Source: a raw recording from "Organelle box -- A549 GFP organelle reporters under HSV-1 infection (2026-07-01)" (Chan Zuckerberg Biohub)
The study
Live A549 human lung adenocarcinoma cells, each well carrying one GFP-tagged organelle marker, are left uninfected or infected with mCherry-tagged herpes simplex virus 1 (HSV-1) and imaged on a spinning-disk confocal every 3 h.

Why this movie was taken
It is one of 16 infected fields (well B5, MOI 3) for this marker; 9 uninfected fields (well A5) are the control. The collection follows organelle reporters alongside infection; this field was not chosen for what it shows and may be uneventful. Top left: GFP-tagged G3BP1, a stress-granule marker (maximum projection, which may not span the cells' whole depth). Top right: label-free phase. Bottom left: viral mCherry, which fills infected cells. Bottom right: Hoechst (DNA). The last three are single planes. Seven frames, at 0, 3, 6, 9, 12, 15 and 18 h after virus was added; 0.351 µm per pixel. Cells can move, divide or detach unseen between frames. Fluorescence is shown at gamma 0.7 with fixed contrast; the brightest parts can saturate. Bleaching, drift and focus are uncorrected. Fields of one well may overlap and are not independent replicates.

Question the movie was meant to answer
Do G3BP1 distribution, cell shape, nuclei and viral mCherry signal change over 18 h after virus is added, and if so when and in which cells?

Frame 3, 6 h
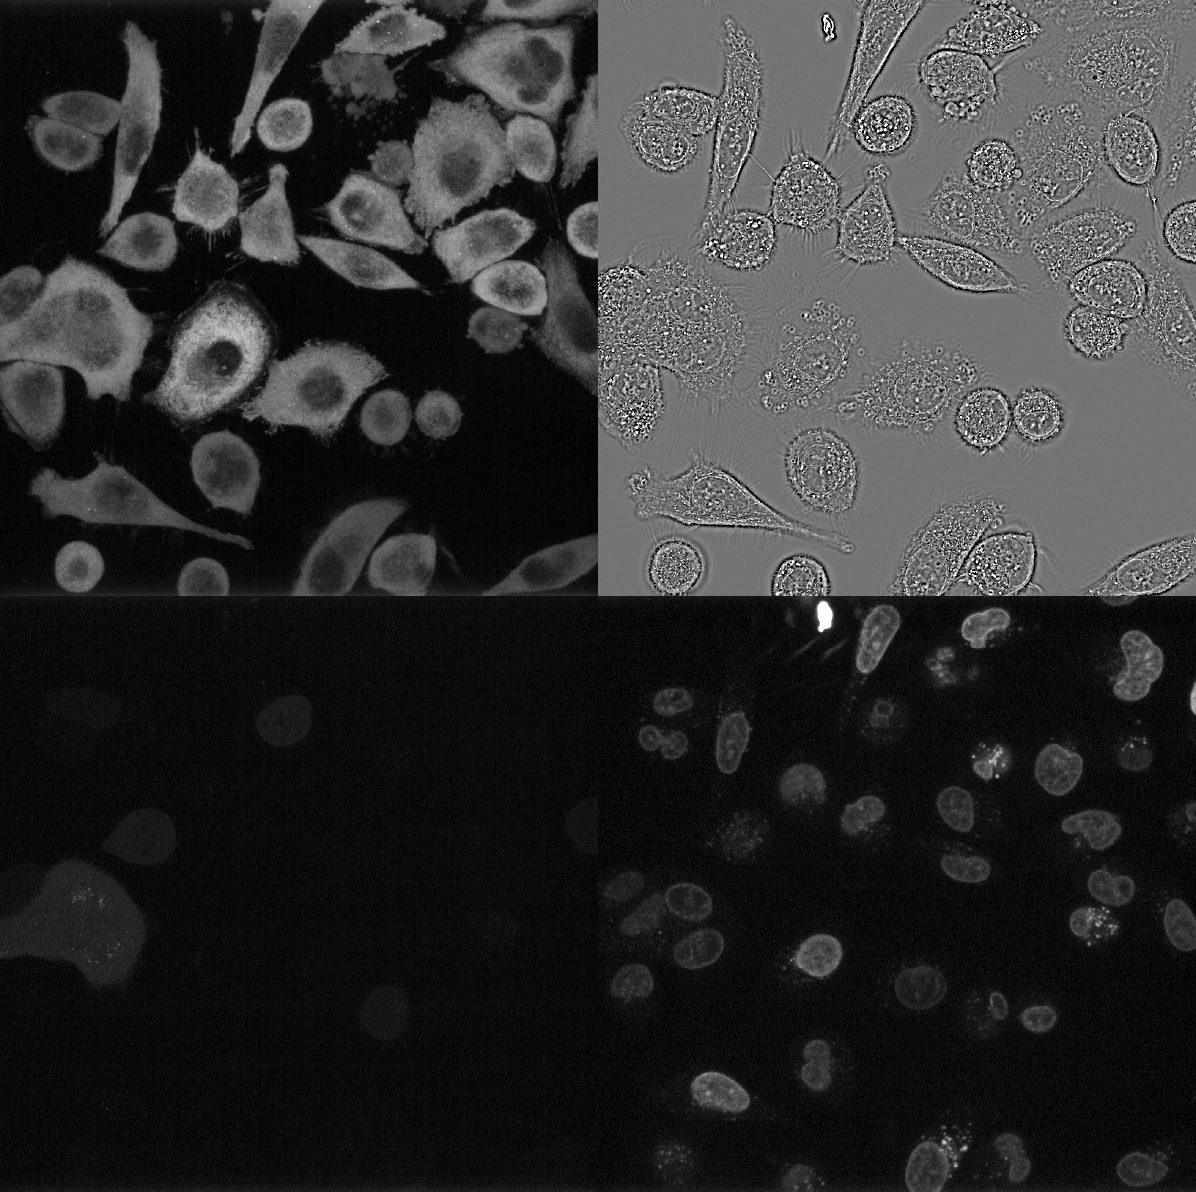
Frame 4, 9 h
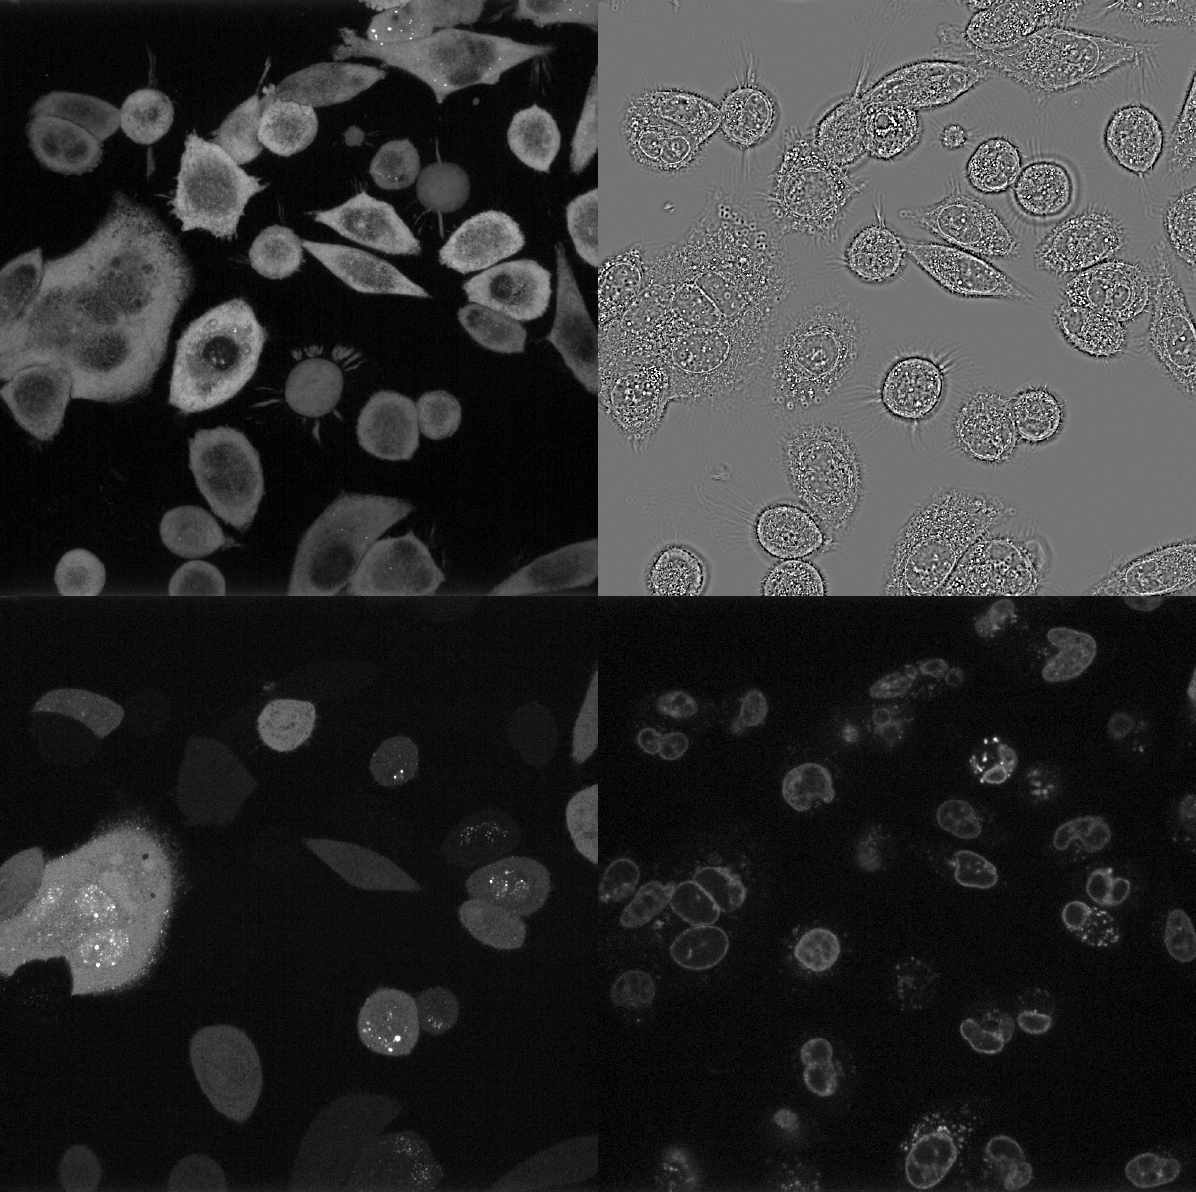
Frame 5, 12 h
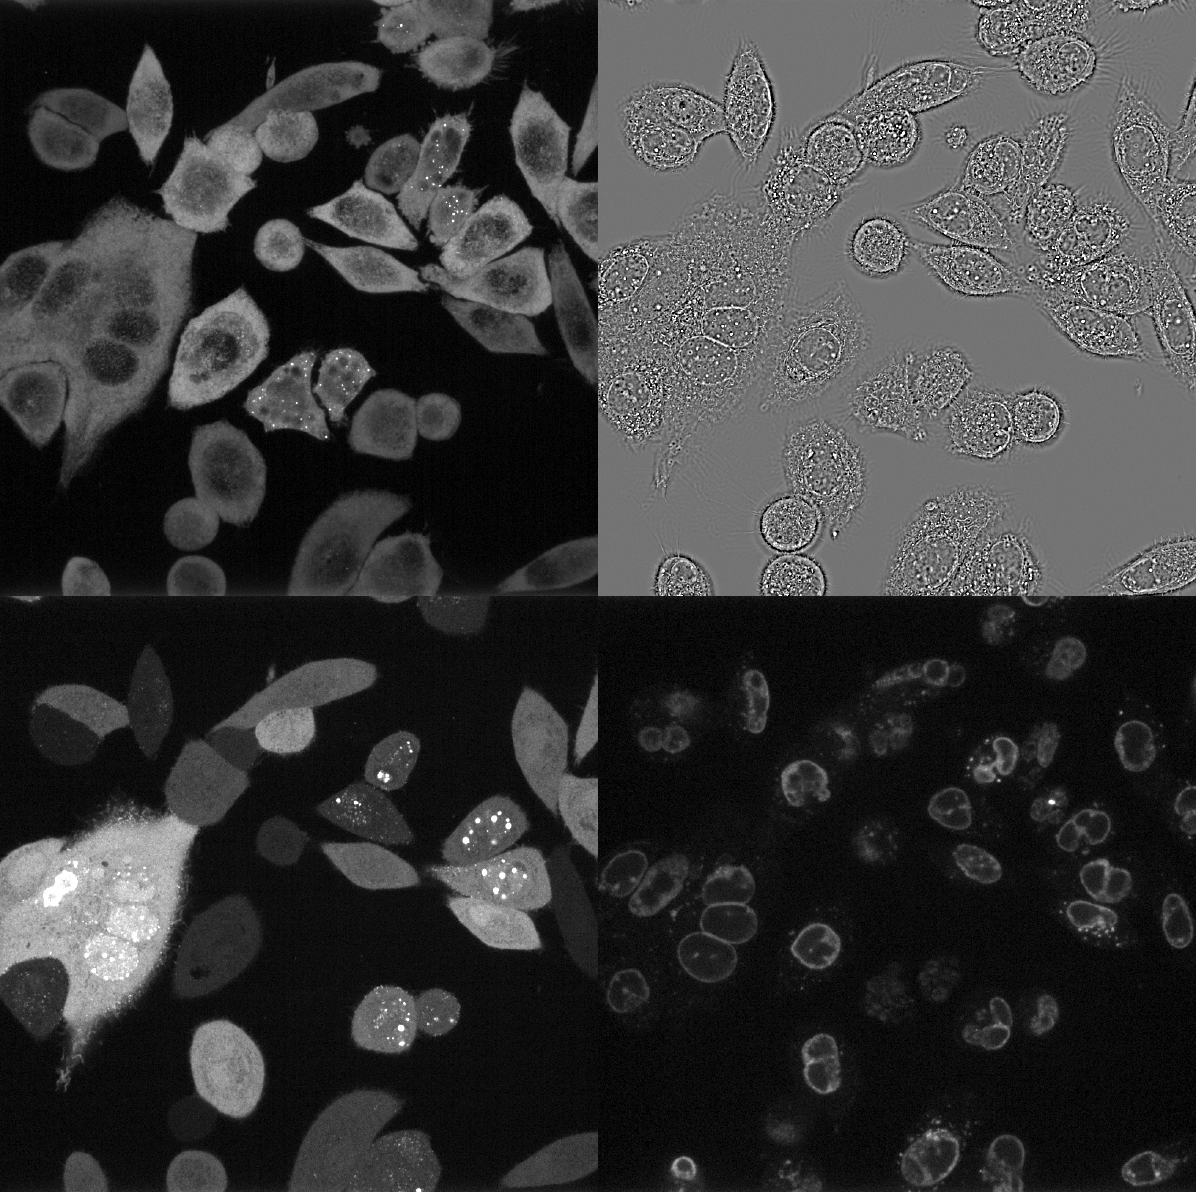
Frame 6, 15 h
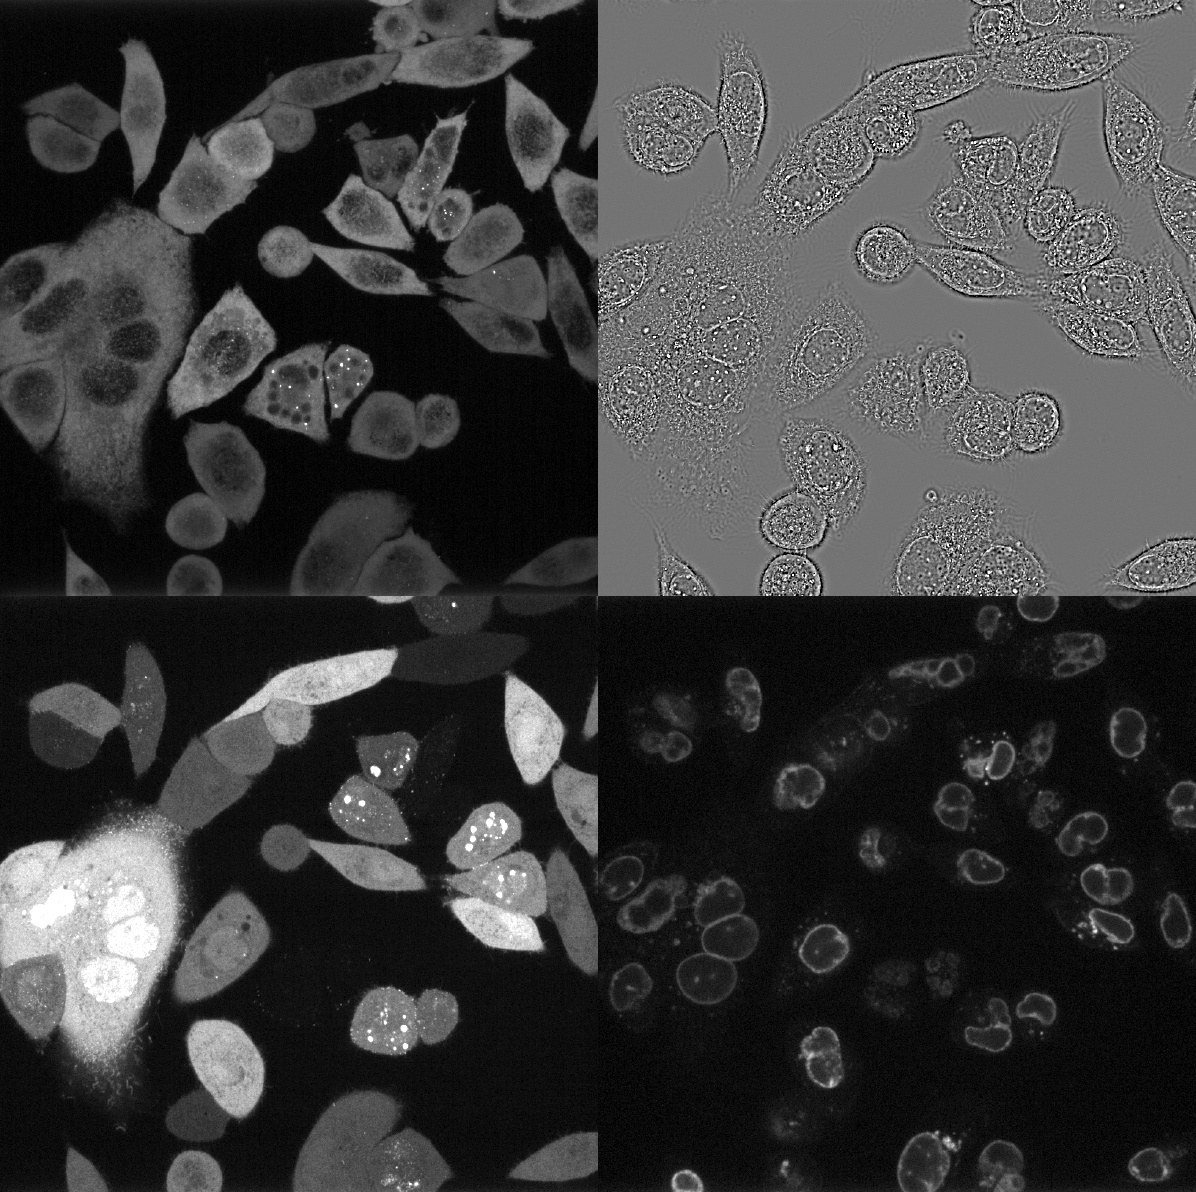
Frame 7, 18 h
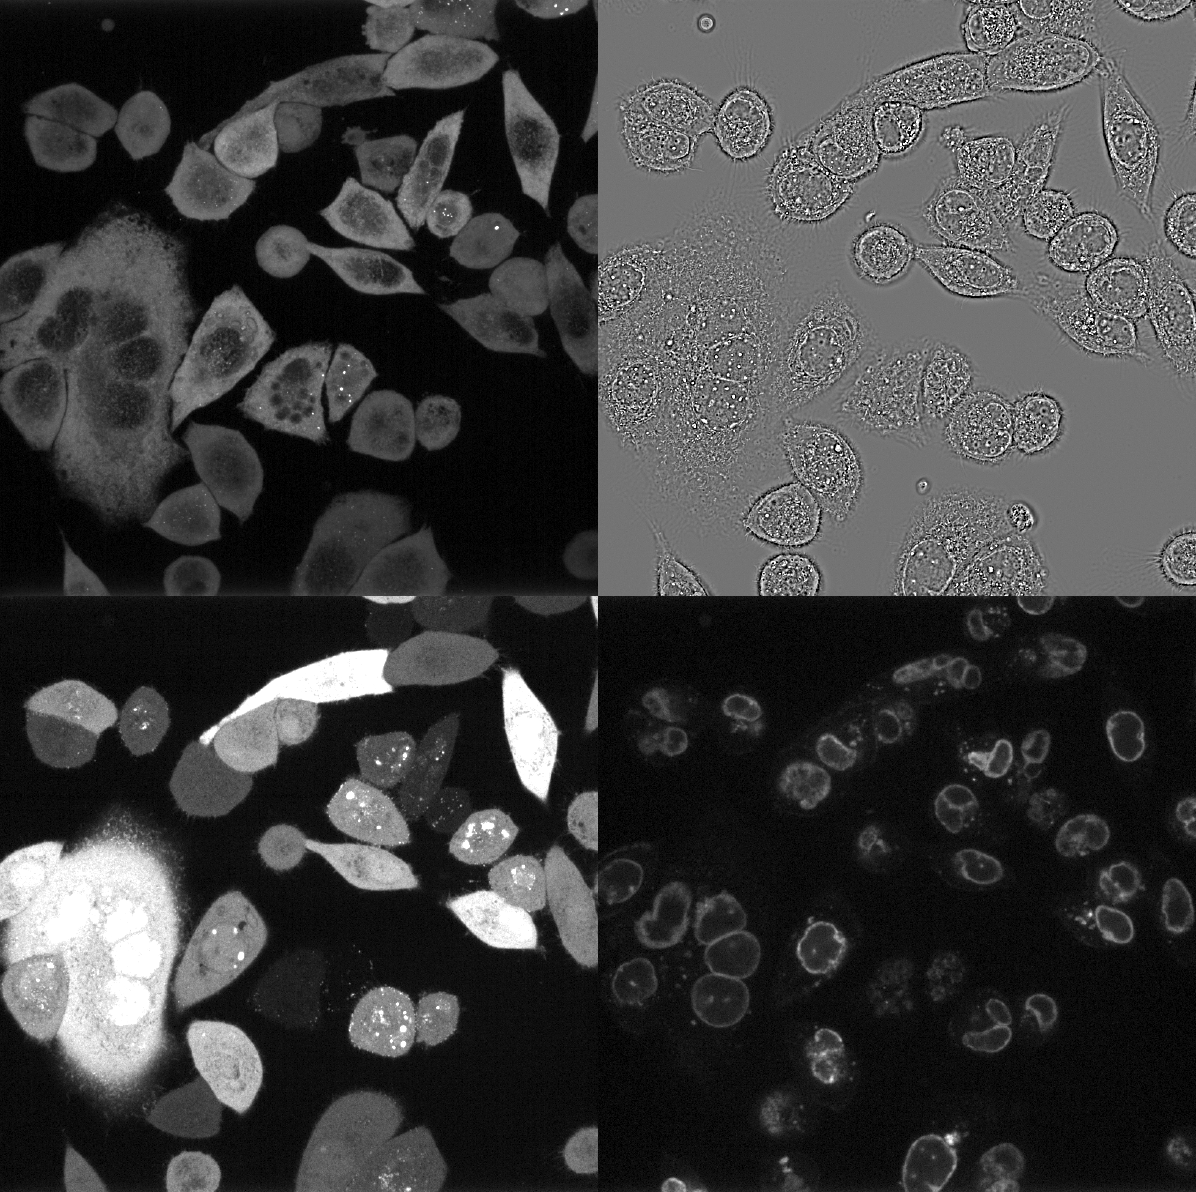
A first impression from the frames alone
G3BP1 granules appear in probable daughters of two faulty-looking mitoses, with Hoechst split into several small bodies. At 9 h both rounded cells show uniform G3BP1 and scattered Hoechst clumps with no granules. At 12 h each is replaced by a respread pair with many bright G3BP1 granules, several small Hoechst bodies and round G3BP1-free areas. The match in both pairs suggests a link between mitotic exit, micronuclei and RNA stress. In other work, ICP0 disrupts centromeres and mixing of nuclear RNA at mitosis can activate PKR. That these cells were infected below the mCherry threshold is a guess, and the divisions were not caught directly. An uninfected cell also formed granules, so infection may not be needed.

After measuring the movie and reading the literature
Failed divisions and protein granules in HSV-1-infected cells
In a herpes-infected culture, two rounded cells with scattered DNA were replaced by four cells with broken-up nuclei and G3BP1 dots, but at least 11 cells elsewhere in the same well gained such dots with no division seen, so a faulty division is not needed for the dots.

What could not be tested comes first. Nothing here measures ICP0, nuclear envelope, PKR or a second granule protein; the divisions fall in 3 h gaps; and granule rates were not compared between dividing and non-dividing cells matched for mCherry. Cause is therefore unproven.

What is seen: in 2 of 2 events a spread cell with one smooth nucleus rounds up by 9 h with even G3BP1 and scattered weak Hoechst, then is replaced by a touching pair. All 4 of 4 probable daughters contain granules: 10-16 spots at 12 h, 4-6 at 18 h, against 0 in each rounded parent. Most G3BP1-poor areas coincide with Hoechst bodies. Maximum projection could hide granules in thick round cells, and a single Hoechst plane could make a lobed nucleus look split, but the matched pattern lasts three frames.

mCherry rises by 18 h in three daughters and marginally in the fourth, so late-expressing infection is likely for these cells. One further event, cut by the edge of B5_1, shows clumped Hoechst while round at 6 h, then a fragmented nucleus and granules; its mCherry rises from 16 to 87. None of eight hand-picked control mitoses or probable mitoses had this outcome. The nearest paper opened reports stalled mitosis and division without segregation in ICP0-expressing cells, so the nuclear part is a known kind of effect.

The link from mitotic exit to granules is weaker. At least 11 cells in three other infected fields gained granules at 6-9 h with unbroken nuclei and no division in view. Spots are denser in mCherry-low area in all four fields at 9 and 12 h, though barely so in B5_15 at 12 h (0.97 v 0.62), and the main 12 h value is mostly the daughters themselves. Contrary cases exist: a B5_2 cell stayed granular while mCherry-positive, and granular B5_1 cells stayed near background mCherry to 15-18 h, so low mCherry may mean early, restricted or no infection. One uninfected edge cell had puncta. Automatic spot totals were higher in controls because of cytoplasmic texture, so no infected-versus-control rate is claimed.

The best reading, at about 0.6, is parallel effects in the infected well. An added effect of mitotic exit survives at 0.2: three of three events were granular, but two were selected for that, and all come from one well. G3BP1 alone cannot separate stress granules from RNase L bodies. The source record is silent. Only the combination was not found in print.

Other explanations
1) Faulty mitotic exit triggers or boosts granules. For: 0 spots while round, 4 of 4 daughters granular, few other granular cells in the main field at 12 h, third event also granular. Against: not needed in at least 11 cells; 3 events, one well, two of them selected because they were granular. About 0.2. 2) Rounding or mitosis only hides or dissolves granules, which appear when interphase resumes. For: even GFP while round. Against: nothing decisive; no granules were seen before rounding at 6 h. Compatible with the main explanation; not separable at 3 h. 3) Infection-independent missegregation or stress: about 0.1. For: one uninfected cell at the edge of A5_5 had bright puncta at 15 h; some control and early infected-well nuclei are already lobed. Against: 0 of 8 control mitoses; mCherry rises later in 3 of 4 daughters and in the third event. 4) RNase L-dependent bodies instead of stress granules: open, A549 can make them. 5) Wrong parentage or imaging artefact for the whole sequence: under 0.05.

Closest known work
Nearest opened: PMC3447814 (passages). It states, citing earlier work (Lomonte & Everett 1999 among it, not opened), that cells expressing ICP0 before mitosis stall in early mitosis, then divide prematurely without segregation, giving aneuploidy. Same: abnormal mitosis with HSV-1. Differs: no G3BP1 and no followed granular daughters in the passages read. PMC11234502 (passages): A549 activate RNase L on dsRNA, which inhibits stress granules and promotes RLBs; differs: not HSV-1 or mitosis in those passages. Not opened, abstract openings only: PMC6821131, PMC6070287, PMC11083458, PMC7101438: vhs, dsRNA/PKR and early translational shutoff. Left as new: only the combination of fragmented nuclei and G3BP1 granules in the same post-rounding cells, 3 events. It was not found in title/abstract searches of open papers, which is weak evidence of absence.

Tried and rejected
Empty-vacuole reading of G3BP1-poor areas: rejected for most. Eight candidate tiles screened for further mitoses in other infected fields: only B5_1 (450,560) qualified. The screen was by eye, so mitoses with clean or non-granular outcomes may be missed. Loose spot threshold flagged nearly every bright cell at 0-3 h; dropped. Stricter detector still gives 123-256 hits per control frame, more than infected frames (24-133 at 6-9 h), and 0-6 per control daughter region, from texture of bright cytoplasm. So spot counts do not show granules to be commoner in infected wells; that comparison rests on the eye. Positive check: 32 and 34 spots in one visibly granular B5_1 cell. Projection and excerpting: GFP is a maximum projection, so a thick round cell could mask small granules and dots may overlie nuclei; Hoechst is one plane, so a lobed nucleus can look like separate bodies and a rounded cell may be out of focus; Hoechst also dims across the infected field, so its weakness alone means little. These could exaggerate the contrast at 9 h. They do not readily produce many Hoechst rings at matching G3BP1-poor areas over 12-18 h, or focal dots in all four daughters. The 3 h interval hides the divisions.

